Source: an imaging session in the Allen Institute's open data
# A motor cortex neuron that did most of its work after it was paid

For thirteen minutes, one neuron in the upper layers of a mouse's motor cortex controlled the animal's water. When the neuron brightened, a spout moved towards the mouth. The mouse collected 55 rewards in 64 trials, and failures almost vanished after the first few minutes. This looks like a neuron being trained.

The cells suggest otherwise. The neuron was fairly quiet while it could earn water, and produced most of its signal after the water had come. It was a late member of a local group whose response began as the tongue touched the spout, and the same cells had been active together before the task started. Meanwhile the spout was carried a good part of the way by flicker in a dim signal. The session shows an existing, probably movement-related group of neurons at work, and how success can rise with no detectable gain in useful bursting.

## The circuit and the task

Layer 2/3 of primary motor cortex is a recurrent network that combines sensory and frontal input and passes its activity to the output neurons of layer 5. A brain-computer interface tests how flexible this network is by making reward depend on a single cell, the conditioned neuron. In published work with this task, mice raised that neuron's activity about 2.2-fold within 40 trials, while most surrounding cells changed little (Daie et al., 2026, bioRxiv preprint).

Here, 20 hand-picked cells were imaged about 19 times a second, 125 µm deep, near the top of layer 2/3, in a five-month-old male. The mouse expressed the red calcium indicator jRGECO1a under the Thy1 promoter, which mainly labels excitatory pyramidal neurons (Dana et al., 2018, PLoS One). It had also been prepared for viral labelling of noradrenaline neurons, but the signals are taken here to be cortical cell bodies and say nothing about noradrenaline. Activity is given as the percentage by which fluorescence exceeds a cell's resting level at the time. A burst means a clear calcium transient; spikes were not recorded.

Each trial began with the withdrawal of the spout and a sound. The conditioned neuron then had 10 s, the earning period, to bring the spout about 6 mm closer, in nine steps. The spout stepped when the cell's fluorescence passed a threshold, with a lag of about 0.1 s, and stepped faster the brighter the cell. Once it arrived, the first lick released water. After a reward, the next trial waited until the cell had been quiet for half a second, and began 2 s later. The 64 trials were preceded by about a minute of imaging with no task and by nine warm-up trials at lower thresholds. How much training the mouse had on earlier days is unknown.

## 1. The conditioned neuron was most active when it could earn nothing

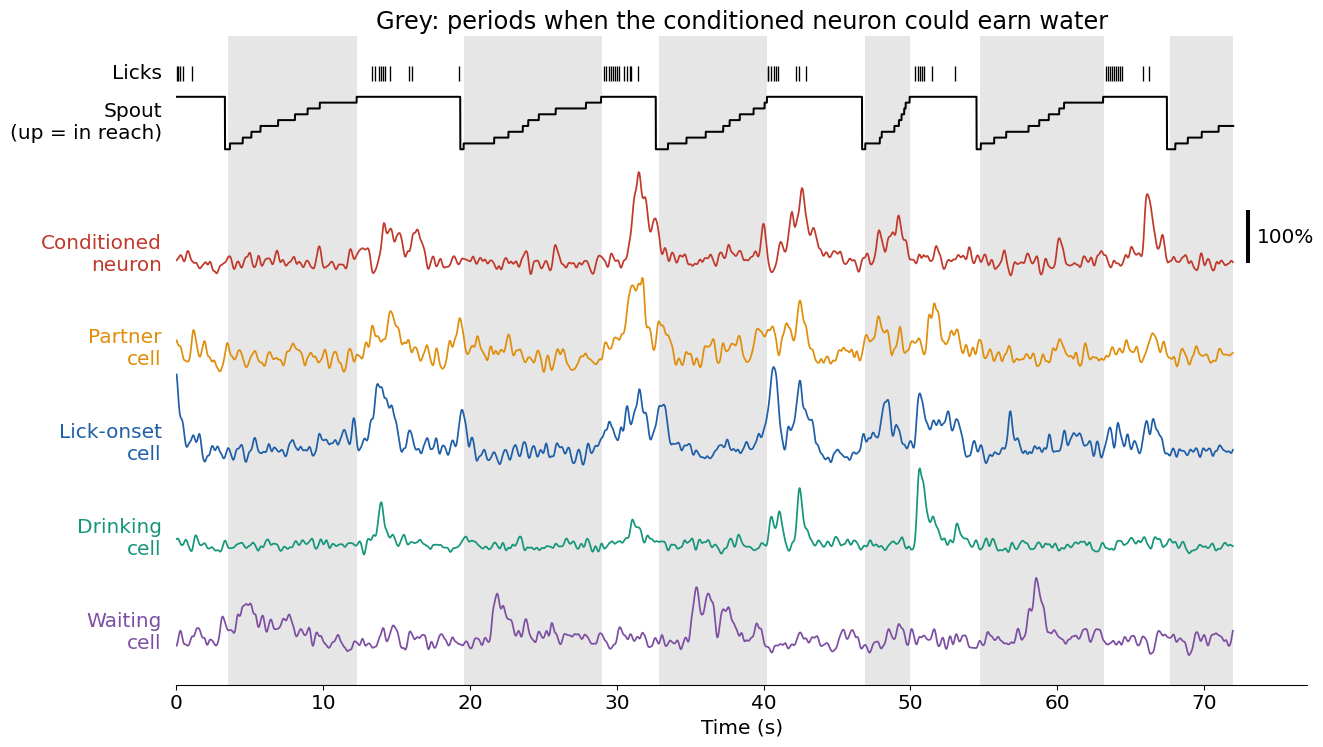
The figure shows a selected 72 s from mid-session, with five cells named for their behaviour. In most grey earning periods the conditioned neuron barely stirs and the spout inches forward. The large bursts come after licking has begun.

Over the whole session, earning periods took up 54% of the time but held only 28% of the neuron's summed signal. The intervals between a reward and the next trial took up 35% of the time and held 61%. The rules exaggerate this contrast, because a trial cannot start until the cell has paused. But it also holds in a fixed window: from 1 to 3.3 s after reward the cell averaged 33% above rest, against 7% during earning periods. It rose more than 50% above rest after 37 of the 55 rewards, and more than doubled in brightness after 21.

These late bursts had a cost. The wait from reward to the next cue ranged from 3.7 to 10.3 s and lengthened with the neuron's activity (rank correlation 0.60). The cell that was meant to fetch water was postponing the next chance to get it.

The published study also saw activity in conditioned neurons after reward, and attributed it to lingering activity from the end of the trial. That does not fit this cell. Its signal averaged 35% shortly before the first lick, as expected when brightness is what delivers the spout. It fell to 9% just after the lick and climbed back to 38% two to three seconds later. The late bursts were new events, which points to a fresh input arriving after the drink. The trough between need not mean inhibition, since bursts far from any licking faded nearly as fast.

## 2. The cells followed the lick, not the cue

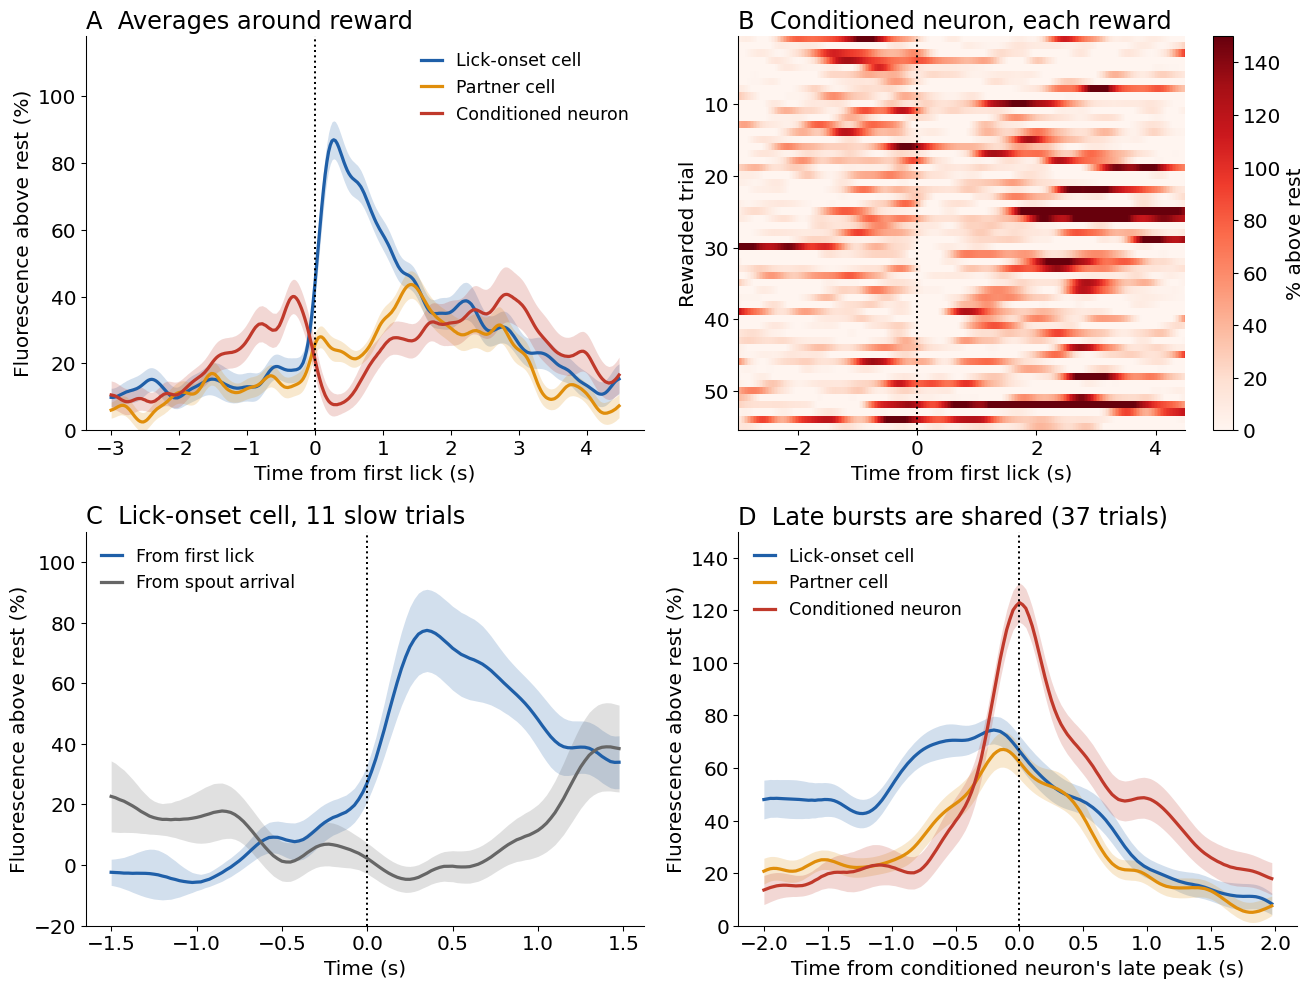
None of the 20 cells changed detectably in the second after the starting sound; all average changes were within about 5%. After reward, 16 of 20 brightened and one dimmed, beyond what randomly shifted event times produced. Many of these responses were small and shared, and finding 7 explains why the count of 16 is generous.

The clearest response belonged to the lick-onset cell (blue in panel A). It rose on 54 of 55 rewarded trials, by 85% at the peak of its average. The rise began within about one imaging frame of the tongue touching the spout, and was half complete 0.05 s after contact. The cell also responded on six of the seven rewarded warm-up trials.

This was not a response to the spout's arrival. The mouse usually licked about 0.3 s after arrival, but on 11 trials it delayed for 1 to 5 s. On those trials the cell sat at its resting level when the spout arrived, and stood 70% above it just after the mouse finally licked (panel C).

Because contact released the water, timing cannot separate a motor command from the touch of the spout or the water itself. But the cell also rose at later touches that released no water, and it burst before the task began, so movement or touch is the likelier driver. The missing cue response may partly reflect which cells were picked. In the published study, many neurons did respond at trial start, and conditioned neurons were deliberately chosen from those that responded weakly.

## 3. A prompt response was followed by irregular, shared bursts

The first bout of licking was short, typically seven licks in 0.8 s. The cortical response lasted about three seconds and, on average, had an order. The lick-onset cell peaked 0.3 s after contact, and a second cell, the drinking cell, at 0.5 s. The cell most closely correlated with the conditioned neuron, its partner, peaked near 1.4 s, after both short and long bouts. The conditioned neuron came last, with a broad peak near 2.8 s (plausible range 1.2 to 3.0 s). Among twelve clearly responding cells, the order of peaks in one random half of the trials predicted the order in the other (rank correlation about 0.6).

Single trials looked less like a relay than these averages suggest. The first stage was sharp and almost never failed. The conditioned neuron's bursts came at different delays, or not at all (panel B), and they were usually shared. On 29 of the 37 trials with a late burst, the partner peaked within half a second of the conditioned neuron, against 12 expected by chance. It typically led by only 0.1 s, and the lick-onset cell rose again too (panel D).

One clue suggests what the late stage reflects. After the main bout, the mouse made 46 further touches of the spout that followed a pause, typically 2 s after reward. Just after those touches the conditioned neuron averaged 51% above rest, compared with 32% at the same delay on other trials and 9% after the first lick. The partner and lick-onset cells rose as well. So the conditioned neuron did not report spout contact as such, but it did accompany whatever the mouse was doing during some of those stray touches.

A reasonable guess is that the group receives two kinds of drive. One comes with the first lick and bypasses the conditioned neuron. The other comes with a later, loosely timed action, such as shifting posture or wiping the mouth, and recruits the cells almost together. Without video, the movements cannot be named.

## 4. Success rose without more useful bursting

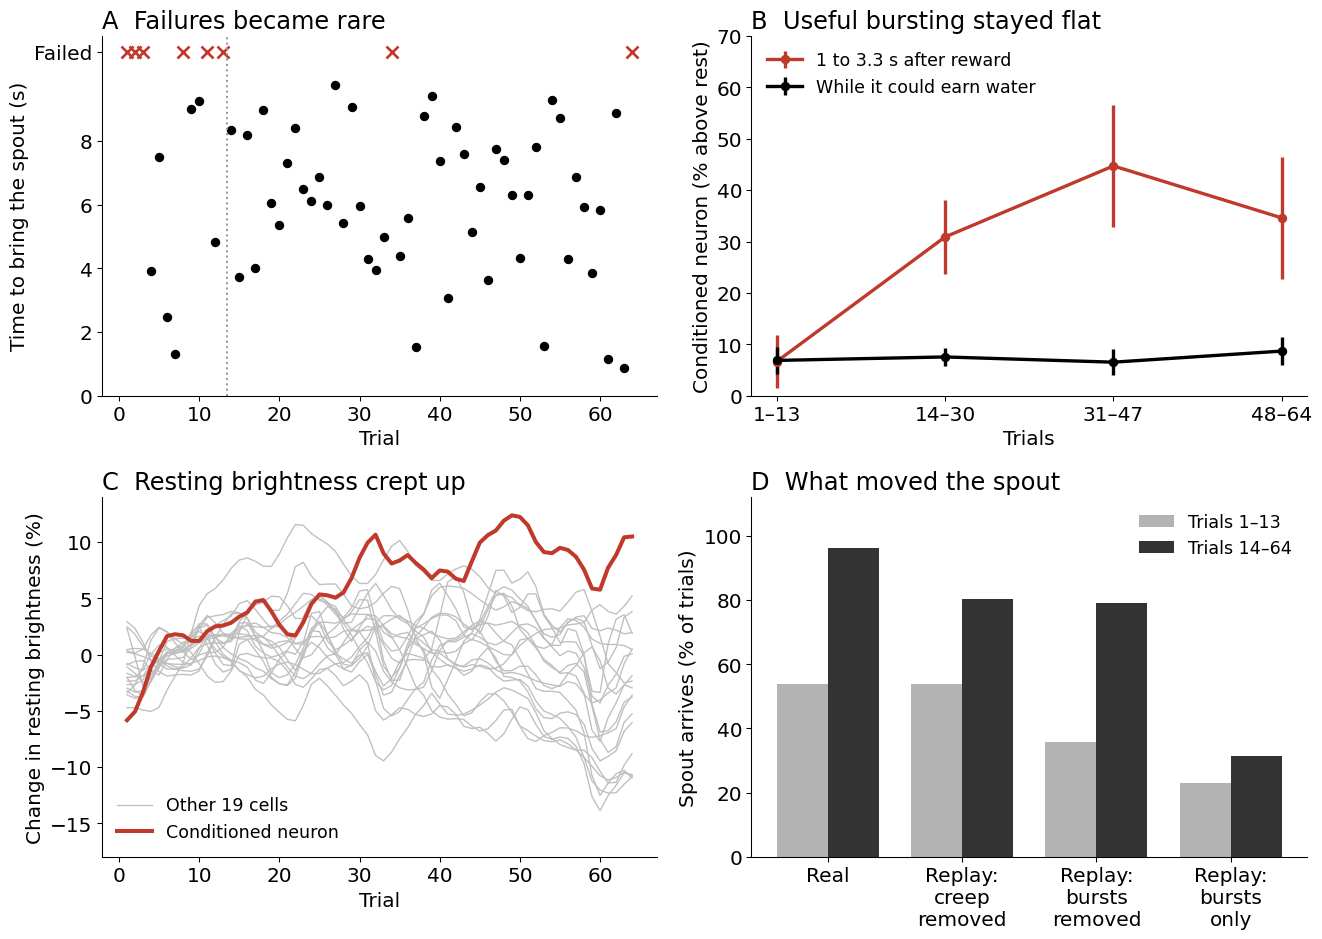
The spout arrived on 7 of the first 13 trials and on 49 of the remaining 51 (panel A; the dividing line was drawn after seeing the failures). The final trial was cut short when imaging ended, and on one late trial the mouse left the spout unlicked. Successful trials took a median of about 6 s and did not become faster.

The conditioned neuron's activity during earning periods was 6.8% above rest in the first 13 trials and 7.6% afterwards (panel B). The uncertainty on that difference is about six percentage points either way, so even a near doubling could be hidden. But activity in the last second before reward, where the published study found its clearest gains, tended if anything to fall. Activity after reward did rise, from 7% over the first seven rewards to 31–45% in later blocks, although it varied so much that the trend across trials was not significant.

Two other things changed. First, the threshold had been raised after the warm-up, in which the spout arrived on eight of nine trials. The early failures therefore followed a harder setting. Second, the neuron's resting brightness, between bursts, crept up by 7.5% from the early to the later trials (panel C). This was the largest rise among the 20 cells, whose median change was near zero, though other cells drifted by up to 6% in either direction.

The creep has two possible explanations. The cell may have increased a steady, low rate of firing that cannot be resolved into bursts. That would be real adaptation, and its being greatest in the rewarded cell is suggestive. Or the cell may have shifted slightly within its measuring window, since the tissue drifted by 2 to 3 µm. This session cannot decide between them.

## 5. The resting signal did much of the earning

A 7.5% change mattered because the signal was dim. From frame to frame it flickered by about 26% of its resting level, with almost no carry-over between frames, as expected from counting few photons. The threshold lay only 28 to 37% above rest, and one bright frame could trigger a whole step. One in seven frames outside any burst crossed it, and 55% of the spout's advances occurred outside a clear burst, or about 40% if faint transients also count.

The consequences can be estimated by replaying the neuron's signal through the spout's control rule. The unaltered signal reproduces the outcome of 63 of 64 trials, with a median error in arrival time under 0.2 s. With clear bursts removed, leaving resting brightness and flicker, the spout still arrives on 70% of trials, against the real 88%. That figure falls to about 50% if faint transients are removed too, or if the flicker is replaced by idealised noise. With the bursts kept and the flicker removed, the spout arrives on only 30%.

The burst-free replay even appears to learn, improving from about a third of the early trials to 79% later (panel D). Giving the early trials the later resting brightness lifts them from 7 successes to 12 of 13. Holding resting brightness at its early value lowers later success from 96% to about 80%. The creep can therefore explain part of the improvement, and possibly most of it.

This offers a possible reason why bursts did not move into the earning period. Reinforcement needs a difference in outcome between doing something and not doing it. Bursts did speed the spout, but a mouse that simply waited would often have been paid anyway.

## 6. The same group was active before the task began

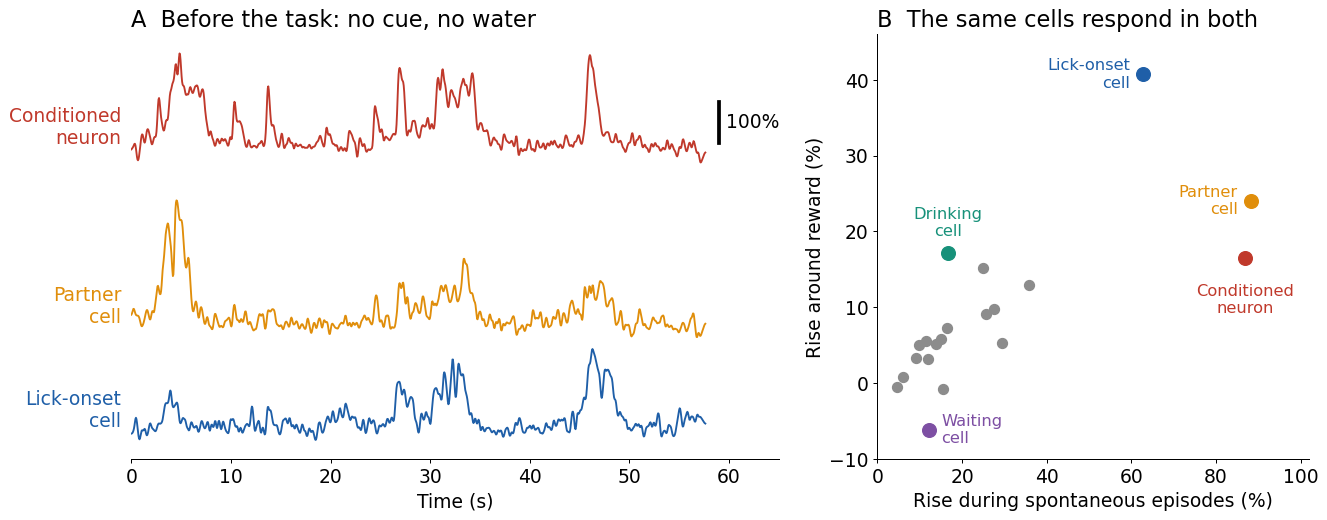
In the 58 s without cue or water, the conditioned neuron, its partner and the lick-onset cell rose together in a few episodes lasting several seconds. The conditioned neuron was more active then than in the task, averaging 35% above rest against 14%. Its largest bursts tripled its brightness in both conditions. Replayed through the control rule, this pre-task signal would have delivered the spout in 84% of ten-second windows, close to the real success rate. The cell may well have been chosen for being lively in that minute, so its later decline deserves little weight.

The cells that rose most during spontaneous episodes were those that later rose most around reward (panel B; rank correlation 0.80, or about 0.6 after allowing for some cells simply having larger signals). The pattern of correlations across all 190 pairs also carried over into the task (correlation 0.61). It remained, more weakly, after discounting the fluctuation common to all cells (0.31).

The conditioned neuron's closest partner was the same in both conditions, with a correlation of 0.77 before the task and 0.60 during it. These were probably not two views of one cell: each sometimes burst alone, and at the first lick the partner brightened while the conditioned neuron faded.

Drinking therefore seems to recruit a group that already existed and that needs no water to become active. Common input related to body movement or arousal is the simplest explanation. Local connections may contribute, since correlated neurons in this layer tend to excite one another when stimulated (Daie et al., 2026), but no connections were measured here.

## 7. A few cells stood out from a shared movement signal

The brain typically shifted by about 1 µm after reward, and the group's average signal tracked tissue displacement both before and during the task (correlations up to about 0.5). Once everything predictable from displacement is discounted, only two to five of the 16 reward responses remain, depending on the delay allowed, always including the lick-onset cell's. The conditioned neuron's late response shrinks from 27% to an unreliable 9%.

That test is severe, because a body movement can both displace the brain and truly excite neurons. Movement-related firing is widespread in electrical recordings, and especially strong in motor regions (Wang et al., 2025, Nature Neuroscience). Judging from quiet periods, the displacement at reward, measured only about once a second, would by itself change the five named cells by less than 2%. That is far below the 17 to 41% average rises of the four that responded. Their large bursts are very probably neural.

The small responses are less secure, since they may be light from surrounding axons and dendrites. Six cells rose significantly more than the typical cell across the reward period, and the conditioned neuron did so in its late window.

Two cells, both visible in the first figure, were unusually selective in opposite ways. The drinking cell placed 28 of its 29 large transients (over 50% above rest) in the 3.3 s after the first lick, a window covering only 24% of the session. The lick-onset cell was much less exclusive, with 47 of 77.

The waiting cell placed 18 of its 20 large transients in earning periods, though that is fewer than the conditioned neuron's 29 there. It was the only cell to dim significantly across the reward period, by 6%, and it was almost independent of the others: its correlation with their average was 0.04, against a typical 0.54. It was singled out after the fact, and it did join some episodes before the task, so its preference is tentative. It might be driven during stillness, or inhibited when the movement-related group becomes active.

## What to take from one session

In this mouse, most of the sampled cells in superficial motor cortex brightened when water was collected. One neuron marked the first lick reliably, others joined in irregular episodes over about three seconds, and at least one kept apart. The conditioned neuron belonged to those later episodes, and 64 trials did not detectably move its bursts to the time when they were useful.

Twenty selected cells over thirteen minutes cannot show how common this is, and they do not contradict the learning seen elsewhere. They do suggest a test. With a threshold safely above the flicker, waiting would stop paying. If the late bursts reflect a movement that the mouse can make at will, those bursts, and probably the partner cell's too, should then shift to the start of the trial.

